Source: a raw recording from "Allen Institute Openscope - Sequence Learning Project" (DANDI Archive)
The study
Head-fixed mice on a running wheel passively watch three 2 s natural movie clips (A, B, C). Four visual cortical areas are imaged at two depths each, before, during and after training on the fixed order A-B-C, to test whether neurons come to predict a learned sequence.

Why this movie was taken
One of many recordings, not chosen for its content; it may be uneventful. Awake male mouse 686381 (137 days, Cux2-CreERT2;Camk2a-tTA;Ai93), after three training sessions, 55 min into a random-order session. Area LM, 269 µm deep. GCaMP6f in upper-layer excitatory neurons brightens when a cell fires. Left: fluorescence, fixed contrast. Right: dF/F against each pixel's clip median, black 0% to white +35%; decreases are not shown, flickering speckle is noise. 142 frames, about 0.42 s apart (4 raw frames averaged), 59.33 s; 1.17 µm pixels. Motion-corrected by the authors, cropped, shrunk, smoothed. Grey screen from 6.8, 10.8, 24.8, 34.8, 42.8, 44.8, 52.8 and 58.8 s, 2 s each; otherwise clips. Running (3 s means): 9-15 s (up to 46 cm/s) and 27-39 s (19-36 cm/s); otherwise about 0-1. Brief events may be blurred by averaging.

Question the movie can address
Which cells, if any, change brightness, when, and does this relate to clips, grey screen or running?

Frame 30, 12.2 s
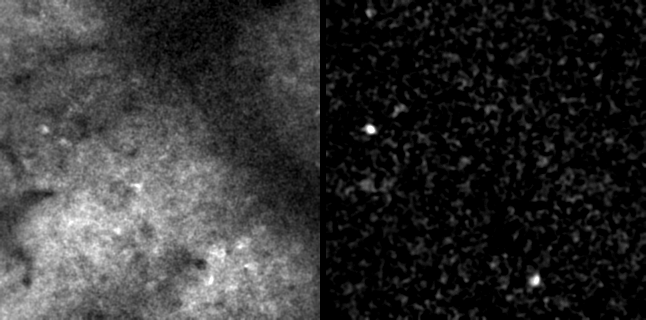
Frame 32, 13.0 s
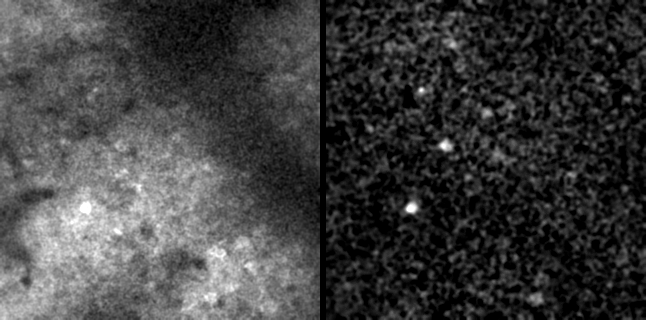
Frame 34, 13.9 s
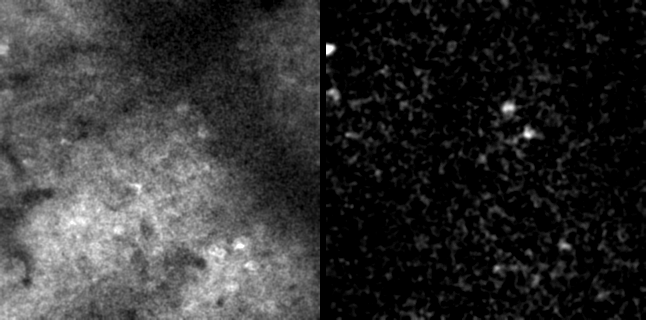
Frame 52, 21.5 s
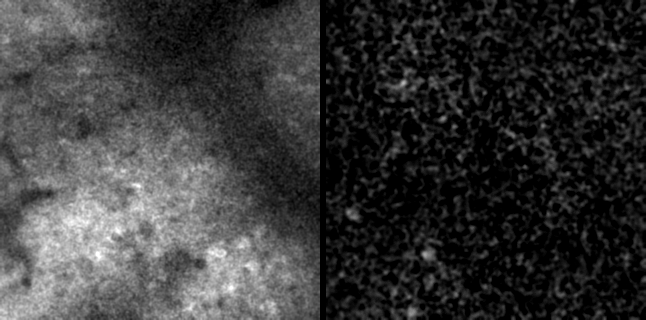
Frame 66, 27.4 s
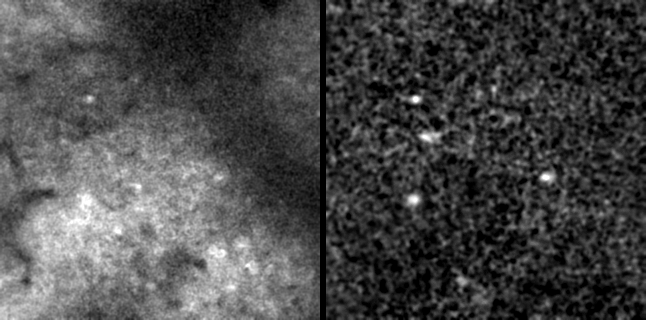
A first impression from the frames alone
One neuron active only around grey gaps, after clips A or C but not after B. The sheets show it at one fixed position at 8.4, 11.8, 12.2, 35.3 and weakly at 59.3 s, with a trace at 37.0 s just after a gap. The notes place its rises about 0.5-0.8 s into grey and find it silent in gaps after B and in the second of two consecutive gaps. It could signal the offset of particular images, grey itself, or a missing expected clip. The delay is long for a simple offset response. The preceding-clip dependence rests on very few gaps.

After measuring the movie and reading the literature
A visual neuron firing in some blank gaps
In one minute of recording, one mouse visual-cortex neuron fired only around blank-screen periods, in 3 of 3 complete blanks after clips A or C and 0 of 4 others, which is too few, and too mixed up with running, to show that the preceding clip matters.

What cannot be decided comes first. This clip has no gap after B in which the mouse ran, and neither pupil, the rest of the session nor a pre-training recording was available. The cause of the gap preference is therefore untested.

What is seen is clear for one cell in one movie. A round source in the dimmer tissue at left lights up in the greys at 6.8, 10.8 and 34.8 s, at 0.65-0.72 dF/F, 20-22 times the noise. It responds in 3 of 3 complete gaps after A or C, 0 of 3 after B and 0 of 1 after grey. None of 22 clips starts a rise. The final frame, just into a grey after A, is 7 SD up. The pattern survives changes of disc size. Without neuropil subtraction, a clip-time bump reaches 3.3-4.0 SD, far below the gap events. A tight onset rule picks this one source of 53; shifted data give any such source in 2%, a looser rule in 12%.

Raw data handling did not create the events: motion is at most 0.3 px and few pixels saturate. Averaging four frames does limit timing, so a lag of 0.24-0.73 s is all that can be said. Excerpting one minute is the serious limit, since it leaves seven complete gaps.

Grey preference is ordinary. It passes the same rule in 3 of 4 other movies with grey, weakly in V1 and not in the same mouse's earlier LM movie. STIM-OFF cells are published (PMC12094227), as are grey-responsive cells in sequence learning (PMC10849505).

Preceding-clip dependence would go beyond those STIM-OFF cells, which did not differ significantly between images. The split has p = 0.029, picked after looking; running against still gives p = 0.048 on the same gaps. Of 13 grey-preferring cells tested, 3 reach p < 0.05 uncorrected, and the other two fire in one run of greys after B. In the same mouse's PM movie both running gaps, after B, hold 7 and 9 active cells against 0-1 in still gaps, but running raises clip activity there too. In this LM field running gaps hold no more active cells than still ones, and the target fires at 6.8 s while still, so running is not the full account either.

A learned missing-clip signal is poorly supported: the cell ignores out-of-order clip transitions and gaps after B.

I conclude a grey or offset response of a known kind (about 85%), clip selectivity possible (about 35%), training unlikely (about 5%).

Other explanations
1) Running or arousal gates a grey response (about 35%). For: all 4 silent complete gaps fall at 0-1 cm/s and 2 of 3 responding gaps in running bins; cells (14,42) and (279,210) respond mainly in those two gaps; in the same mouse's PM movie 7 and 9 cells are active in the two running gaps, both after B, against 0-1 in eight still gaps. Against: the target fires at 6.8 s and starts at 58.8 s while still; across this LM field running gaps do not hold more active cells (3, 4) than still ones (5, 4, 3, 1, 2); in PM running also raises clip-time activity (5.67 against 1.5 cells), so that effect is not specific to grey; the target is silent in clips with running. 3 s running bins blur when running starts in the 10.8 s gap.
2) Random gap-to-gap reliability (about 25%). For: other cells skip gaps without an obvious rule; the LM field is not silent after B, with 4, 3 and 2 active cells. Against: three large responses, four complete absences.
3) Learned missing-clip or prediction signal (about 5%). Against: silent at A-A, A-C, C-C and C-B transitions, which also break A-B-C, and after B, where C is missing.
4) Coincident spontaneous bursts (about 3%): checks.
5) Motion, neuropil or display (under 2%): shifts at most 0.3 px; pattern holds with and without subtraction.

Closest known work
Nearest opened: PMC12094227 (passages). Same: mouse visual-cortex STIM-OFF cells, suppressed during images, active between images and in omissions, more modulated by running and pupil than STIM-ON cells; the preceding image can be decoded above chance after its offset. Differs: spikes, flashed images in a task, and STIM-OFF responses not significantly different between images. Left as new, if true: preceding-clip selectivity of one grey-only LM cell, which is unproven here.
PMC10849505 (opened passages): V1 L2/3 sequence learning; gray-responsive cells about as common before as after training; temporally specific activity in grey between sequences; 1 of 107 B-responsive cells fired exclusively in the omission. Differs: V1, gratings, omission made by holding an image.
Not opened, abstract opening only: PMC5030095 (context-dependent running effects), PMC2785877 (cat V1 fading memory).
PMC7237886 (opened passages): the terms searched gave nothing on this.

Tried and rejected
Motion (at most 0.3 px), neuropil and ROI size as causes. Saturation: 0-6 of 49 disc pixels clip at event frames, so peaks are slightly underestimated and timing is unaffected (that script then stopped on an empty window and was rerun as). A first disc 3 px off centre halved amplitudes, corrected in a check. In checks the window excluded the last frame (58.8 s gap); a check includes it. Tracking to the earlier LM movie: fields register (r 0.74), no event at the matched spot, depth uncertain, so not read as absence. Clip-locked cells as a positive control for the same rule: A 2, B 0, C 1 of 53 in this movie, so the test finds stimulus-locked cells but few.

